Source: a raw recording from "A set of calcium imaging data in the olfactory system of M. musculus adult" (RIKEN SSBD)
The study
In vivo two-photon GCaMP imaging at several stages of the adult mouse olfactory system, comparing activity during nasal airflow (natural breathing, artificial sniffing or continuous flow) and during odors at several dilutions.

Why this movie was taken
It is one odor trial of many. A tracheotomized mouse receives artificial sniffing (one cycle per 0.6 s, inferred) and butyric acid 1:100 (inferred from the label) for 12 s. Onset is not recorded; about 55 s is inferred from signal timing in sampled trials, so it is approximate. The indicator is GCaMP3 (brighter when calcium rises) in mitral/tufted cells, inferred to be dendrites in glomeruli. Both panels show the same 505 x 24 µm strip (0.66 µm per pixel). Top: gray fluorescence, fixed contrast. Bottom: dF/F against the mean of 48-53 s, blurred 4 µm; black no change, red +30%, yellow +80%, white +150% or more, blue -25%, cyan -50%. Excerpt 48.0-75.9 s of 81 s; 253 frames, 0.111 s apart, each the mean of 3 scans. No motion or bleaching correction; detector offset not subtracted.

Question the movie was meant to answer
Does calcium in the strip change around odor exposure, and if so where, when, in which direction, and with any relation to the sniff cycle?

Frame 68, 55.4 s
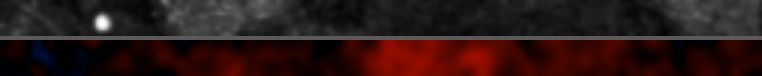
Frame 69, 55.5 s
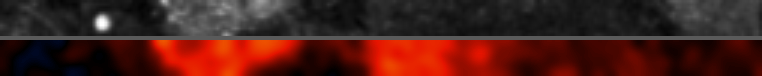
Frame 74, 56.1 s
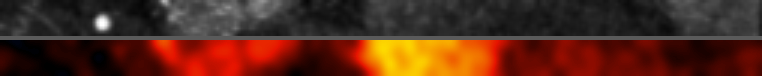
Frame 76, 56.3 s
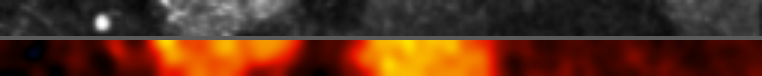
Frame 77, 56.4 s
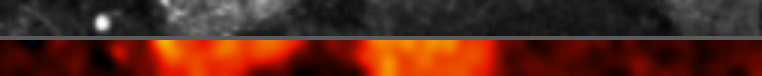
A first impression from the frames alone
Three dendrite groups keep different positions within the same sniff throughout the odor. During odor the central tufts peak first, the near glomerulus about 0.16 s later, and the tissue beyond the bright body about 0.3 s later (values from the notes). At 58.3, 63.1, 65.5 and 67.4 s, when the central tufts are low, the tissue beyond the bright body is raised. At 59.1, 63.9 and 66.3 s, when the central tufts are high, it is weak. Scattered light or one shared focus shift cannot easily produce opposite phases. Mitral and tufted cells are known to differ in sniff phase, with inhibition delaying mitral cells. Stable phases per glomerulus could therefore reflect receptor affinity, odor arrival, or inhibitory delay, and could carry odor identity.

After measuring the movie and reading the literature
Neighboring smell-circuit zones peak at different sniff moments
While one mouse smelled butyric acid, three neighboring patches of its olfactory bulb brightened at three different moments of the sniff, with nearly the same delays in all four recordings of that one field.

What cannot be tested comes first. There is one field of one mouse, one odor, one dilution and no airflow trace. Receptor affinity, mitral versus tufted identity, inhibition and odor coding therefore stay open.

Within that limit the first reader's observation holds. While butyric acid is present, the glomerulus near the bright body peaks 0.169 s after the central tufts, and the tissue beyond the body about 0.31 s after, half of the 0.598 s cycle. Across four trials both lags fall in the expected range in 32 of 32 two-cycle windows. Before odor, measured against the airflow-locked strip, the count is 1 of 20 and 4 of 20.

Could the handling of the data have made this? The strip is a single optical plane, each frame averages three scans, and both panels are smoothed and display-scaled. These blur amplitude but act on all patches alike. The two panels give the same lags, and folding on the cycle gives smooth curves. The excerpt includes the whole odor period. The bright body moves 0.03-0.05 µm with the sniff. Negative crosstalk would have dimmed the far tissue by 10-14% at the first central peak; it changed by -1 to +3%.

The near delay comes with odor: 0.04-0.05 s behind the airflow-locked strip before, 0.15-0.18 s during, 0.11-0.12 s after. It may simply be a later odor component added to the airflow component, so inhibition is not needed there.

The far tissue behaves differently. It hardly responds to the first odor sniff, builds up over about 2 s, alternates with the central tufts, and rises after odor ends: 44, 29, 23 and 42% against 23, 17, 13 and 20% late in odor. Inhibition once per sniff by earlier glomeruli, then release, would fit. Against it, the tissue shows no early dip, its mean rises, and near rises slightly at offset too. Late input with slow release fits as well.

'Central first' needs care. Central crosses threshold first in 4 of 4 trials, but near peaks one frame later on the first sniff in only 3 of 4.

The general result is ordinary for this field. The nearest paper I opened, PMC6597857, reports diverse sniff-linked timing in bulb output cells, with rare suppression. The probable source, Iwata and colleagues 2017, announces phase coding in its title but is known to me only as a reference. What may be new is the slow antiphase tissue with its overshoot, pending that paper.

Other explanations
1. Negative optical or electronic crosstalk from the bright tufts (2%). Fitted slope predicts -9.5 to -13.9% in the far tissue at the first central peak; observed -0.8 to +3.1%, so 0 of 4 fit.
2. Sniff-locked motion or defocus (3%). Displacement 0.03-0.05 µm, bright-body change under 1%. A slow 0.16-0.23 µm shift accompanies odor: below one raw pixel, but axial movement is not measured directly.
3. Scattered or out-of-focus light. Cannot create a new peak time; it may set the intermediate lags in the dark gaps.
4. Sampling, aliasing or three-scan averaging (2%). One clock for all patches; folding gives smooth curves.
5. Indicator kinetics or saturation (10% for part of the near lag). Not excluded.
6. Near as a sum of an airflow component and a later odor component: likely, and compatible with the main reading. The odor-minus-pre vector lags 0.22-0.23 s, so 'inhibition delays it' is not needed.
7. Late olfactory axon input to the far tissue instead of inhibition (about 40%). Cannot be separated here.

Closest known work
Nearest opened: PMC6597857. Same: artificial inhalation, two-photon calcium imaging, output cells of the mouse bulb with diverse sniff-linked timing, and sniff-linked suppression in a few percent of responses. Differs: single inhalations at 0.25 Hz; here steady phases at 1.67 Hz in neighboring patches.
Probable source, not opened: Iwata et al. 2017 (no PMC id found).
PMC7378796 (opened): sniff-locking of axons, mitral and tufted cells; there odor ADVANCES mitral phase, whereas near is delayed here.
PMC8059884 (opened): diverse glutamate and calcium timing in glomeruli; argues against much lateral suppression.
PMC12236928 (opened): cells of later glomeruli suppressed by earlier ones.
PMC5179112 (opened): model, periglomerular inhibition shifts mitral phase.
PMC6397952 (opened): responses to odor decreases in awake mice; related to the overshoot.
PMC13116878 (opened): cites the 2017 paper for airflow responses.
PMC3610170 (opened): mitral/tufted timing, anesthetized and awake; passages read show no antiphase patch.
Left as possibly new: only the slow antiphase tissue with its overshoot, and the near delay that outlasts odor.

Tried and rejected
Rejected: motion and focus, crosstalk, repeated frames, saturation and clipping, coarse sampling, display rendering (both panels agree).
Corrected: plain SDs of the left lag in a check (0.18-0.28 s) are a wrapping error; circular SD is 0.018-0.023 s.
Went against or unusable: right glomerulus has no usable phase during odor (amplitude under 1%). Near also rises a little at odor end (29 vs 25, 25 vs 22, 13 vs 12, 23 vs 15%), so some offset rise is not unique to the far tissue. The far tissue before odor has a weak lag of 0.10-0.14 s. Amplitude fell across trials in no controlled order, so adaptation was not tested.

